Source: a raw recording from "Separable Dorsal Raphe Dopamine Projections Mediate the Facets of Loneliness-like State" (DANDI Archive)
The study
The authors image neurons of the central amygdala in freely moving DAT-Cre mice whose dorsal raphe dopamine neurons express the red-light-gated channel ChrimsonR or tdTomato as a control. Mice are tested group-housed, with or without red light on the dopamine axons in the amygdala, and after 24 h of isolation.

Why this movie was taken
It is one session of many, collected to compare amygdala activity across these conditions. Male C386 (ChrimsonR, subordinate rank) was isolated for 24 h; the red light was off. Neurons express GCaMP7f (brighter when active), seen with a head-mounted one-photon microscope through a GRIN lens. Left: spatially filtered fluorescence. Right: the same field minus each pixel's 25th percentile in this clip. Any outer ring is the lens rim, which can flicker with motion; dark halos round active cells come from the filter. The authors motion-corrected the movie. The clip is 59.7 s (200 frames, each averaging 6 raw frames, about 0.3 s apart), starting 8.0 min into a 16 min session, by protocol with a juvenile mouse and an object present. Approach times and scale are not given; the excerpt may be uneventful.

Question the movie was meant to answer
Which amygdala neurons, if any, change in brightness during this minute, when and where?

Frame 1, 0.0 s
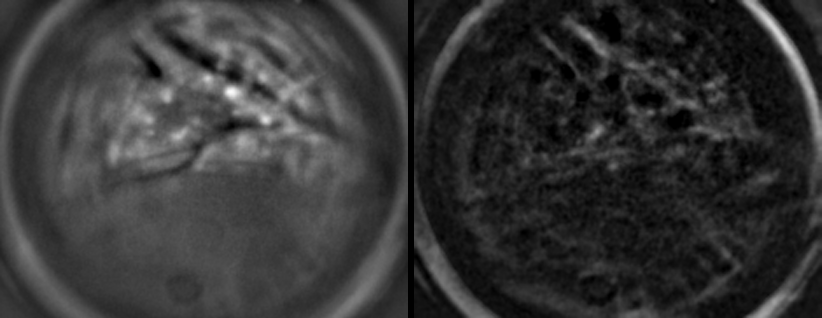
The central amygdala is a mostly GABAergic nucleus whose neurons inhibit one another and send output to brainstem, hypothalamic and extended amygdala targets, helping to set how strongly an animal reacts to salient or threatening events. Dopamine axons from the dorsal raphe end here. In other work, a day of isolation strengthens excitatory input onto these dopamine neurons, and they respond to social contact. In this isolated, subordinate male the red light is off, so ChrimsonR is not being driven and any dopamine release is the animal's own. The recording asks which neurons respond while a juvenile and an object are available.

When a neuron fires, calcium enters and GCaMP7f brightens within tens to hundreds of milliseconds, then fades over roughly a second or longer after a burst, so activity should appear as a compact soma that rises and decays in place.

At the start, GCaMP-bearing tissue fills only part of the lens view, where bright soma-sized spots lie among dark branching blood vessels that absorb light; the rest is nearly featureless, probably out of focus or poorly labelled. No cell is clearly in a strong transient. A small patch beside a vessel exceeds its baseline modestly and could be an active neuron, but the streaks along vessel edges and the bright rim suggest tissue displacement.

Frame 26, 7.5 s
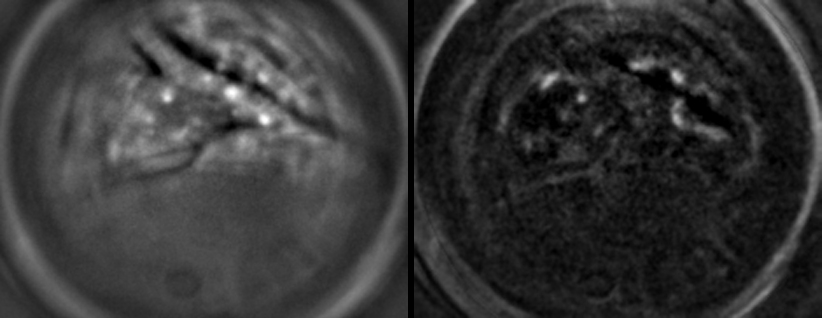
The labelled tissue changes in two ways here: quick shifts shared across structures, which look vascular or mechanical, and slower rises in a few soma-sized spots, which fit neurons taking up calcium. The long oblique vessel absorbs more light and becomes a more continuous dark band by 5.1 s, partly relents at 6.3 s, then darkens again, while the tissue on both flanks brightens. Extra blood in the vessel or a small shift in focal depth as the mouse moves could each do this, and the filter would exaggerate the bright flanks.

A compact soma against the vessel's upper flank is clear by 2.4 s, strongest from 3.0 to 4.8 s and still raised at 7.5 s; its rise overlaps the vessel's darkening, so refocusing remains possible. A soma at the inner end of the short vessel climbs gradually from about 1 s and stands out from 6.3 s. An elongated patch on the outer side of the short vessel and a source on the long vessel's lower flank also climb over several seconds. These climbs continue while the vessel darkens, relents and darkens again, which favours calcium, though flank glow blurs the last one. The patch noted at the start lasts through 3.6 s and then fades, which fits either declining activity or the same tissue shift.

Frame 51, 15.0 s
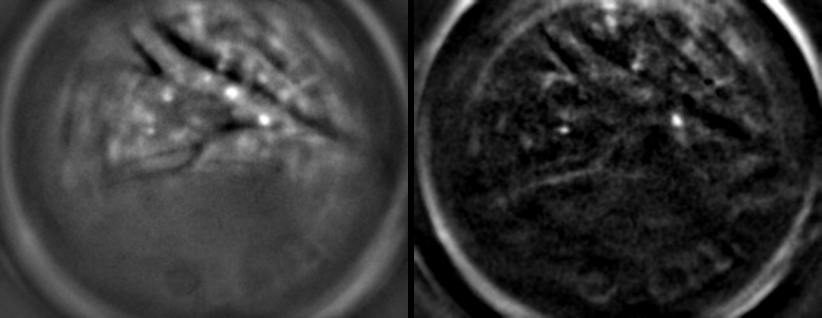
A few separate neurons now look active at different times, rather than the whole population together. The soma at the short vessel's inner end peaks near 8.4 s, falls to half by about 12 s and is weak by 15.0 s, a slow rise and fall in place that fits sustained firing followed by calcium clearance. A smaller soma, between the short and branching vessels, rises weakly at 9.0 to 9.6 s, then jumps to full strength within about 0.6 s between 11.4 and 12.0 s and has lost about 40% by 15.0 s. This abrupt onset away from the large vessels makes it one of the clearest signs of firing so far.

The compact cell on the long vessel's lower flank climbs to a maximum near 12 s and stays bright to 15.0 s while the neighbouring flank glow fades, so sustained or repeated firing is likely. The upper-flank soma weakens from 9.6 s and is low by 13.2 s, although the vessel beside it is then about as dark as during the soma's peak at 4.8 s; falling calcium explains that loss better than refocusing. Another spot, in a gap of the vessel's dark band and clear at 12.6 s, is less certain because it varies with tissue shifts. By 15.0 s, streaks and a brighter rim suggest renewed tissue movement. Without approach times, none of this can be tied to the juvenile.

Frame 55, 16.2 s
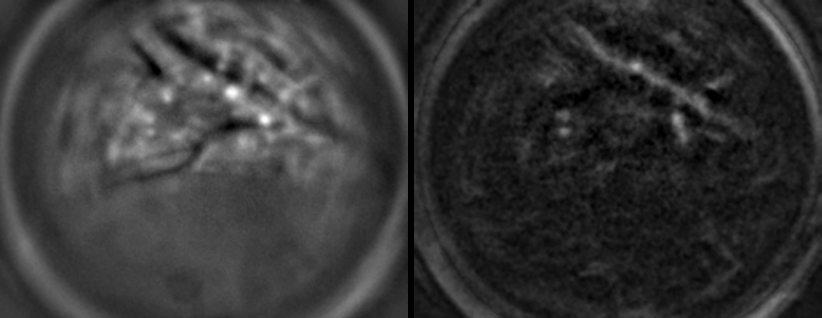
The tissue probably shifts or tilts slightly under the lens here, and this dominates over any new firing. The long oblique vessel absorbs less light, in patches at 15.9 s and then along a continuous line by 16.2 s, while the lower branching vessel turns darker and sharper. Opposite changes in two vessels within about a second, as the rim flickers, fit a change of focal plane as the animal moves better than a shared rise or fall in blood volume.

The compact cell on the long vessel's lower flank stays raised to 15.9 s, then loses much of its excess and looks elongated at 16.2 s. Falling calcium could contribute, but the drop coincides with the vessel change, so it does not securely mark the end of firing. Away from that vessel, the small spot active at 12.6 s persists weakly and unevenly, and a faint neighbour stands out at 16.2 s. Two neurons may be weakly active there, though motion could expose either.

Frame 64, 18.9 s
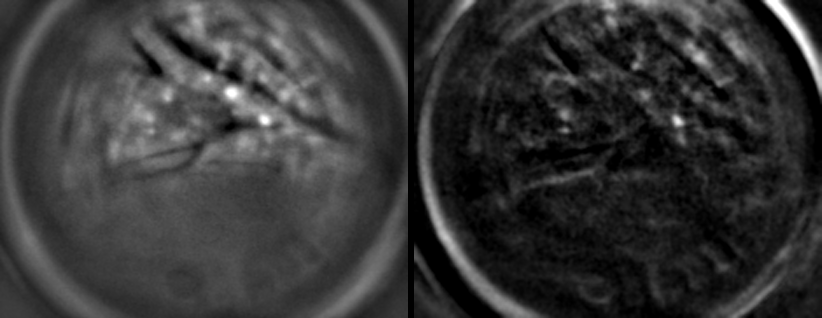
The tissue probably tilts back under the lens, undoing the change at 16.2 s. By 16.8 s the long oblique vessel has lost its bright line and is a dark absorber again. From 18.0 s the lower branching vessel loses contrast and a bright streak grows along it. The two vessels have again changed in opposite directions, while vessel-parallel streaks and the rim strengthen, so movement of the tissue relative to the focal plane remains more likely than a shared change in blood volume.

On the far side of the long vessel, toward the lens edge, an elongated source climbs from about 17.4 s and has roughly tripled its excess by 18.9 s. A neuron may be starting to fire there, but it rises among streaks that run parallel to the vessel.

The compact cell on the long vessel's lower flank regains its excess by 16.8 s, dips at 17.4 s and recovers fully by 18.6 to 18.9 s. Its loss at 16.2 s was therefore probably mostly optical. Sustained or repeated firing remains plausible, but the dips cannot be read as separate bursts. The two small neighbouring spots stay modestly raised, consistent with weak activity in two neurons.

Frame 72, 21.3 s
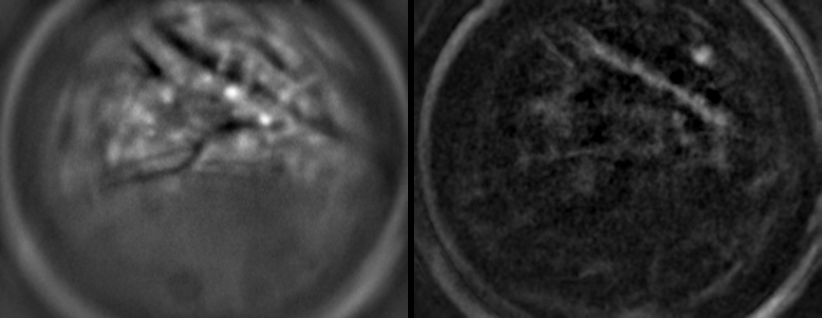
One neuron on the far side of the long oblique vessel, toward the lens edge, is probably firing. At 18.9 s it is part of an elongated, vessel-parallel patch. By 19.8 s it stands out as a compact soma, and it stays bright to 21.0 s before dimming slightly at 21.3 s. It holds its place and roundness while the streaks around it fade and the tissue shifts, which favours a calcium transient of a second or more over refocusing, although motion may have blurred its onset.

The tissue then tilts again. Between 20.4 and 21.0 s the long vessel abruptly absorbs less light along its length, as at 16.2 s, while the streak along the lower branching vessel fades.

The compact cell on the long vessel's lower flank loses excess from 19.8 s, before that switch, and is faint by 21.3 s. Falling calcium may therefore contribute this time. The two small neighbouring spots blur into a weak diffuse glow, so their activity is no longer resolvable.

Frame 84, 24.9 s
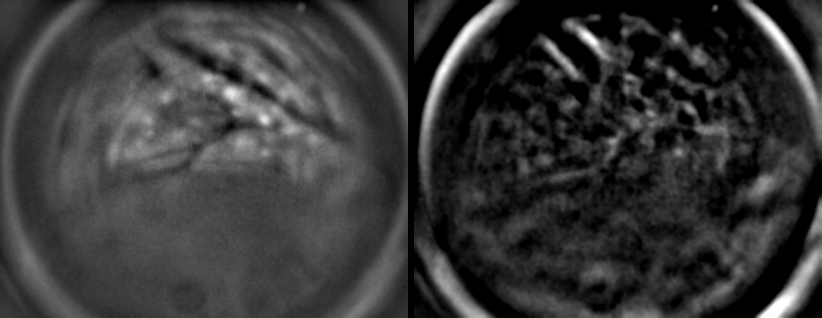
The neuron on the far side of the long vessel passes its peak, and its calcium declines slowly. Its soma stays compact through 21.9 s and falls to about half its peak excess by 23.7 s, then stays near that level to 24.9 s, so calcium is still above its earlier level. It holds its place while the long vessel swings from bright to strongly dark between 21.3 and 22.5 s, which supports the earlier reading of firing rather than refocusing. Its stretched look at 24.3 s comes as the tissue moves, so it is not clear renewed firing.

The long vessel's darkening again looks mechanical, and cells along its lower flank brighten with it at 22.5 to 23.1 s, so their rise cannot be assigned to firing. By 24.9 s the mouse has probably made a larger movement: short vessels lose their dark contrast and become bright streaks, the rim flares, and the labelled tissue breaks into mottling. Weak transients would be hidden here, so no new active neuron can be identified.

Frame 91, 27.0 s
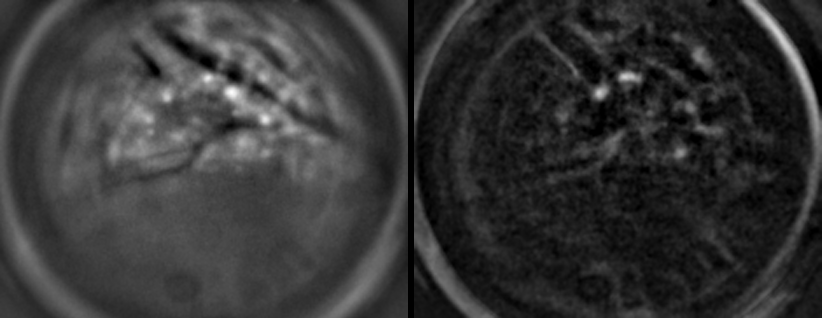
The tissue settles back toward its usual focal plane, and a few neurons again stand out as separate somata. Between 25.2 and 25.8 s the mottling clears, the rim flare shrinks and the long vessel's dark contrast returns, a reversal too quick and widespread to be neural.

The best candidate for firing is a small neuron near the lower edge of the labelled tissue, beyond the lower branching vessel. It is already faintly raised at 24.9 s, brightens by 25.5 to 25.8 s, holds to 26.7 s and weakens at 27.0 s, always compact and in place. That fits a calcium transient, though its rise coincides with refocusing and its drop with a returning streak along the branching vessel.

Two neighbouring sources between the short vessel and the long one emerge by 25.5 s, consistent with sustained activity, but their onset is hidden by the movement. The one nearer the short vessel then holds steady, while the one beside the long vessel is still climbing at 27.0 s. The neuron across the long vessel that peaked near 20.7 s keeps about half its peak excess throughout, so its calcium is clearing slowly or it continues to fire at a lower rate.

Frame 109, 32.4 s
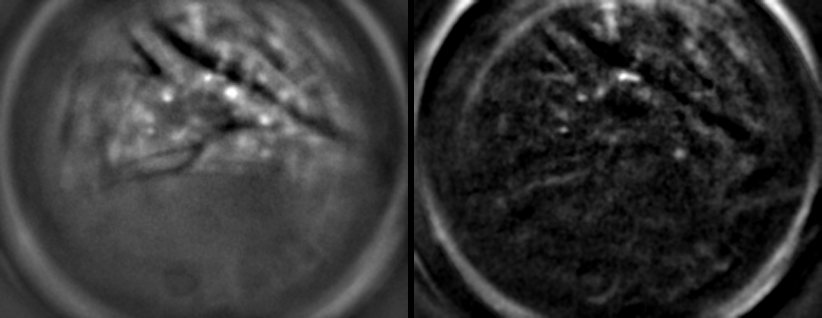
Neighbouring amygdala neurons now diverge, which is better evidence of firing than a shared brightening. Of the two sources between the short and long vessels, the one beside the long vessel keeps rising to a maximum at about 30.5 to 32 s. It remains bright when streaks are weakest, at 28.8 s, so sustained or repeated firing is likely; its two-lobed shape could be two adjoining somata. The other holds to 28.8 s and then declines to about two thirds by 32.4 s, consistent with falling calcium.

A third, smaller soma, at the short vessel's inner end and the same one that peaked near 8.4 s, starts to climb from about 27 s and is distinct by 29 s. Three close neighbours therefore follow three different courses.

The small soma between the short and branching vessels, active earlier at 12 s, rises within about 0.6 s just before 29.7 s and fades over the next few seconds, which fits a second, shorter transient. The neuron beyond the branching vessel dims by 28.8 s but is raised again at 30.6 s; that recovery coincides with the long vessel darkening, so refocusing may contribute. By 32.4 s deeper vessel contrast and rim flare point to renewed tissue movement.

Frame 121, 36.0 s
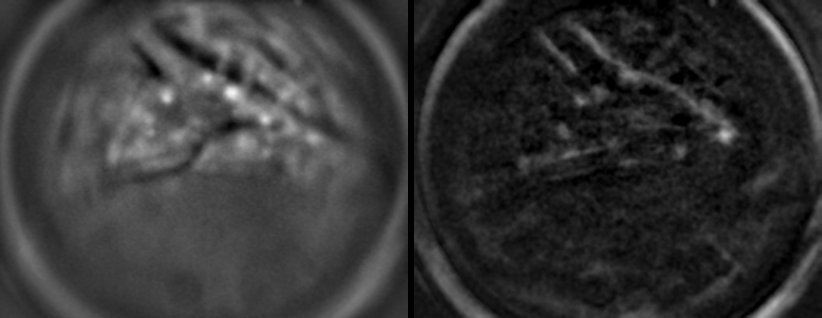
A neuron beside the far end of the long oblique vessel, toward the lens edge, probably starts firing. It is near baseline at 32.1 s, faintly raised at 33.0 s, compact by 33.6 s, and then climbs to a bright soma by 34.8 s that persists to 36.0 s. Most of this rise comes while the vessels are near baseline and streaks are weak, so calcium entry explains it better than refocusing. The short extension toward the vessel at 34.2 to 34.8 s could be a proximal dendrite or a vessel edge.

The soma at the short vessel's inner end climbs to its strongest so far, near 35.1 s, while its immediate neighbour, which led at 27 s, stays at a lower, nearly constant level. Their separation shows that the growing signal comes from a second cell rather than from renewed firing in the first. The elongated source nearer the long vessel stays strongly raised to 34.8 s, then weakens at 35.4 s, before the larger tissue shift. The neuron beyond the branching vessel holds a modest, fairly steady excess.

By 36.0 s the tissue has tilted: both oblique vessels lose absorption together, so the final dimming of several cells is probably partly optical.

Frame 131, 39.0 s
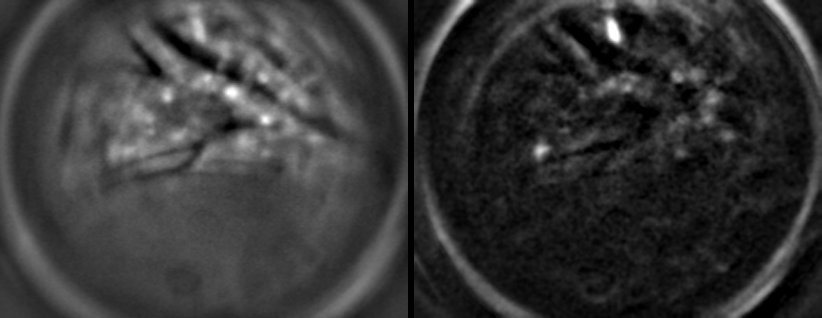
Several amygdala neurons probably begin firing within about a second of one another while the tissue is moving. One, near the outer end of the lower branching vessel, starts at about 37.5 s, is half-way up by 38.1 s and is a bright, compact soma by 39.0 s. It rises in place, which favours calcium entry. Two adjoining somata across the long vessel climb from about 37.8 s, and one on its lower flank follows between 38.4 and 39.0 s. These cells could be responding together to something the mouse does, but the rim flares at 37.2 to 37.8 s, so refocusing may expose some of them at once. A further source, beyond the upper end of the long vessel, becomes the strongest in the field by 39.0 s, but it lies near the lens edge and stretches as the short vessels switch from bright to dark, so displacement may contribute.

The neuron by the long vessel's far end stays bright to 38.7 s while that vessel swings from bright through mottled to strongly dark. This strengthens the earlier firing reading and makes the activity several seconds long. Its weakening by 39.0 s fits falling calcium, but coincides with another tissue shift. The soma at the short vessel's inner end has meanwhile fallen to less than half its 35.1 s strength.

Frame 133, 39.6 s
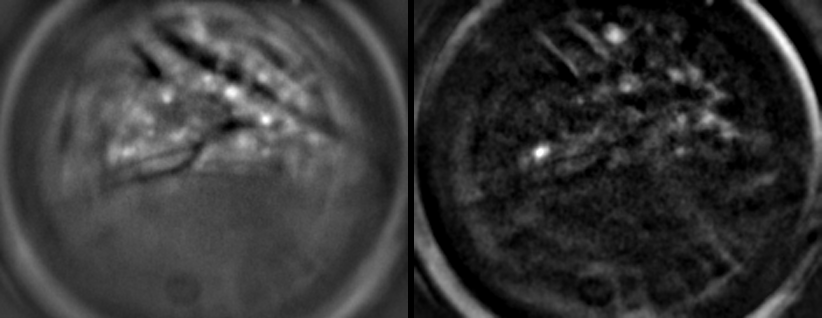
The neuron near the outer end of the lower branching vessel keeps firing, or still holds calcium from a recent burst. Its soma stays compact and in place, and it brightens steadily from 39.0 to 39.6 s. The last step spans an abrupt tissue shift that distorts other cells, which strengthens the earlier reading of a calcium transient.

The source beyond the upper end of the long vessel is bright and stretched through 39.3 s, then shrinks to a dimmer, rounder soma by 39.6 s. That drop is probably too fast for GCaMP7f decay alone, and it coincides with the short vessels turning into bright streaks and the rim flaring. Displacement therefore probably accounted for much of its earlier strength, though a raised neuron may remain there.

The somata flanking the far part of the long vessel sharpen slightly at 39.3 s, while the tissue is fairly still, so some could be active. By 39.6 s several smear or merge with the shift, leaving their firing unresolved.

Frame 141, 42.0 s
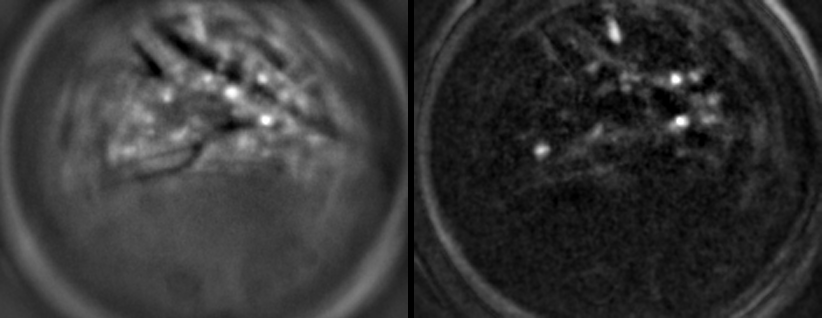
A neuron on the long vessel's lower flank, near the inner end of the branching vessel, is probably firing repeatedly, adding calcium faster than it clears it. It is the same soma that was bright from about 10 to 19 s and then fell to baseline, so this is a second episode in one cell. It is modest at 39.6 s, distinct by 40.8 s, and climbs to one of the strongest in the field by 42.0 s. It keeps rising as the tissue rocks back and forth, which refocusing alone would not explain.

Across the long vessel, two neighbouring somata stay raised and are similarly bright at 40.5 s. At 42.0 s one is brighter and the other weaker, but the vessel beside them absorbs less light by then and the tissue has just shifted, so this divergence does not securely separate their firing. Their persistence through several tissue positions does support calcium in both.

The neuron at the branching vessel's outer end peaks near 39.9 s and has fallen to about three quarters by 42.0 s, a gradual decline. The source beyond the long vessel's upper end nearly vanishes at 41.7 s and returns 0.3 s later, following the tissue shifts, which strengthens the displacement reading.

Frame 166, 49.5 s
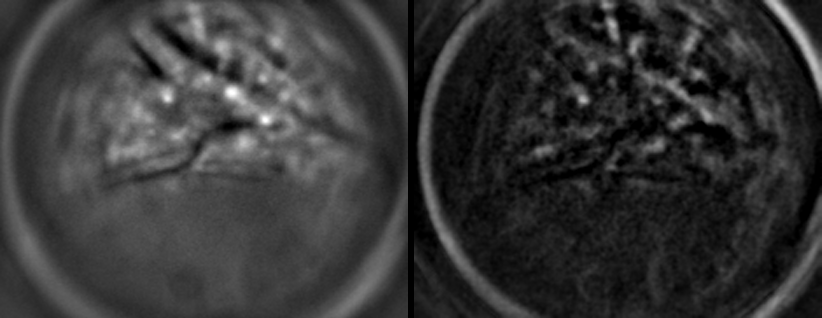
The tissue sits in a displaced focal plane for much of this interval, and calcium probably falls in the neurons that were strongest at 42.0 s. From 43.2 to 47.1 s the branching vessel is a sharp dark absorber while a bright streak runs along the long vessel, and several somata stretch. At 48.3 s the streaks mostly clear. The lower-flank neuron is compact again and somewhat dimmer than at 42.0 s, and the brighter soma across the long vessel is down to about two thirds, which fits less firing, although the optical match is imperfect. Its neighbour stays raised throughout. The neuron at the branching vessel's outer end falls to about half its peak by 45.3 s and keeps a weaker excess to 49.5 s, a slow decline that outlasts 42.0 s.

The soma at the short vessel's inner end probably fires again, its third episode. It is at baseline at 44.1 s, climbs from about 45.5 s, is compact and bright by 48.3 s, and is still raised at 49.5 s even though the tissue shifts back again. Another soma beside the upper long vessel appears at 48.3 s but is stretched by 49.5 s, so its activity is uncertain.

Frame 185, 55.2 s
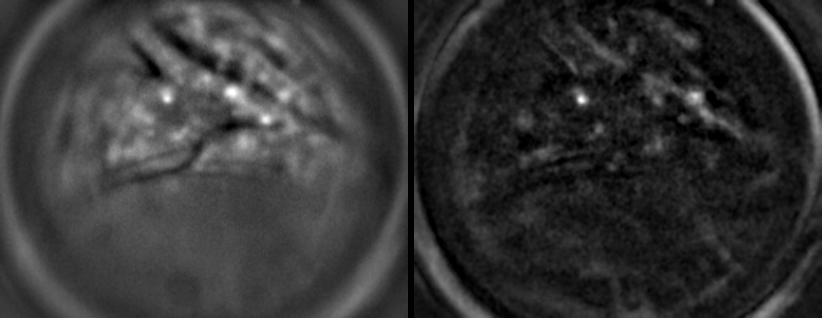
The neuron near the inner end of the short vessel keeps firing, or repeatedly reloads with calcium. Its soma stays compact and raised through opposite tissue displacements, is strongest from about 52 to 54 s and is still bright at 55.2 s, when most streaks have cleared. This strengthens the earlier reading and makes the activity at least seven seconds long, longer than one brief burst would normally leave in GCaMP7f.

A small soma on the long vessel's lower flank probably has a shorter transient. It climbs to a peak at 52.2 s, survives the vessel's switch from dark to bright at 53.4 s, then falls to about half by 55.2 s. Its last climb coincides with a tissue shift, but its decay does not follow the vessel.

Across that vessel, another soma emerges from the bright streak at 54.3 s and remains as the streak weakens, so new firing is likely but its start is masked. Farther across, toward the lens edge, a different soma is sharp and very bright at 52.2 s but stretched before and after, so its strength is partly optical. The source beyond the long vessel's upper end stays stretched and follows displacement.

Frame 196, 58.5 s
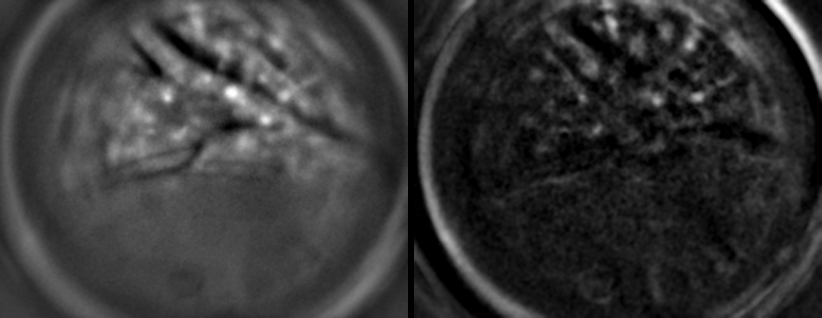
The neuron near the inner end of the short vessel probably slows or stops its sustained firing, and its calcium starts to clear. Its soma is bright and compact at 55.2 s, clearly weaker by 56.4 s and at about half its earlier strength from 57.3 to 58.5 s. The tissue is nearly as free of streaks at 57.9 s as at 55.2 s, so this loss over two seconds fits falling calcium better than refocusing, but a compact excess remains.

The soma across the long vessel probably stays active. It is partly masked as the vessel's bright streak builds to 57.3 s, but it remains in place when the streak fades at 57.9 s and is compact at 58.5 s, after the vessel turns strongly dark. Surviving both vessel states strengthens the earlier reading of firing.

By 58.5 s many somata beyond the upper long vessel stand out together while the branching vessel loses contrast. This again points to a tilt of the tissue, so a shared burst of firing cannot be claimed.

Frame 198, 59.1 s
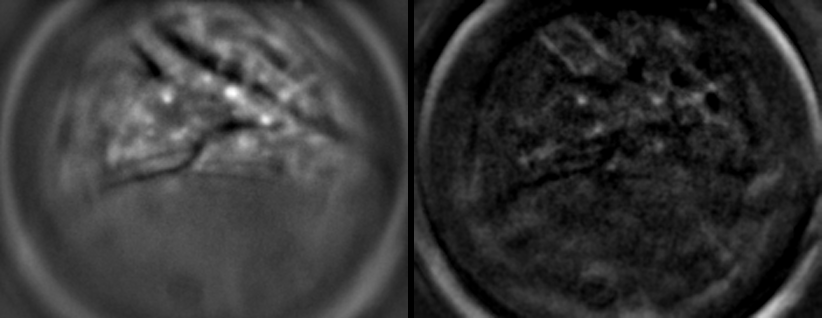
The tissue tilts back under the lens, and the apparent group of active neurons beyond the upper long vessel disappears with it. Those somata hold through 58.8 s, then nearly all lose their excess by 59.1 s, too quickly and too uniformly for GCaMP7f decay across many cells. In the same step the long vessel's outer part loses its extra absorption, the short vessels switch from dark to bright-edged and the branching vessel darkens, having begun to do so at 58.8 s. This supports the earlier caution against a shared burst.

The soma across the long vessel shrinks to a dim, stretched patch, so part of its strength at 58.5 s was probably optical; whether its firing has stopped is unresolved. The neuron near the short vessel's inner end keeps a small, compact excess through the tilt, consistent with weak residual or renewed activity, though refocusing could expose it. No new transient can be identified.

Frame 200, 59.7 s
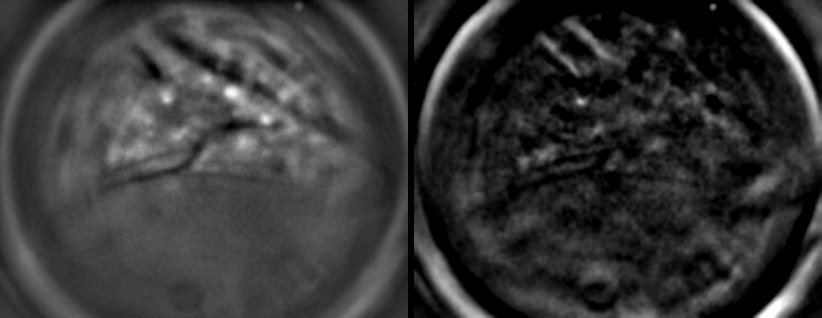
The tissue keeps moving in the direction it took at 59.1 s, and no amygdala neuron shows a new, convincing calcium transient. The bright edges of the short vessels strengthen by 59.4 s and persist, while the rim brightens and mottling spreads even into the region without resolvable cells, which neural firing would not explain. A small excess on the long vessel's lower flank is lost within 0.3 s, probably too fast for GCaMP7f decay alone.

The neuron near the short vessel's inner end remains compact and raised at roughly half its strongest level. Renewed weak firing is possible, but its small sharpening comes with the vessel-edge change. The soma across the long vessel does not recover its 58.5 s strength, so the end of its firing stays unresolved.

Over the minute, the movie supports mostly staggered activity in at least ten neurons, with episodes of several seconds to more than ten and recurrence in some of the same cells, rather than one shared population response. The main exception is a cluster of rises near 38 s, which began during tissue movement. Without approach times or a matched comparison, the movie cannot link that activity to the juvenile, isolation or dopamine.

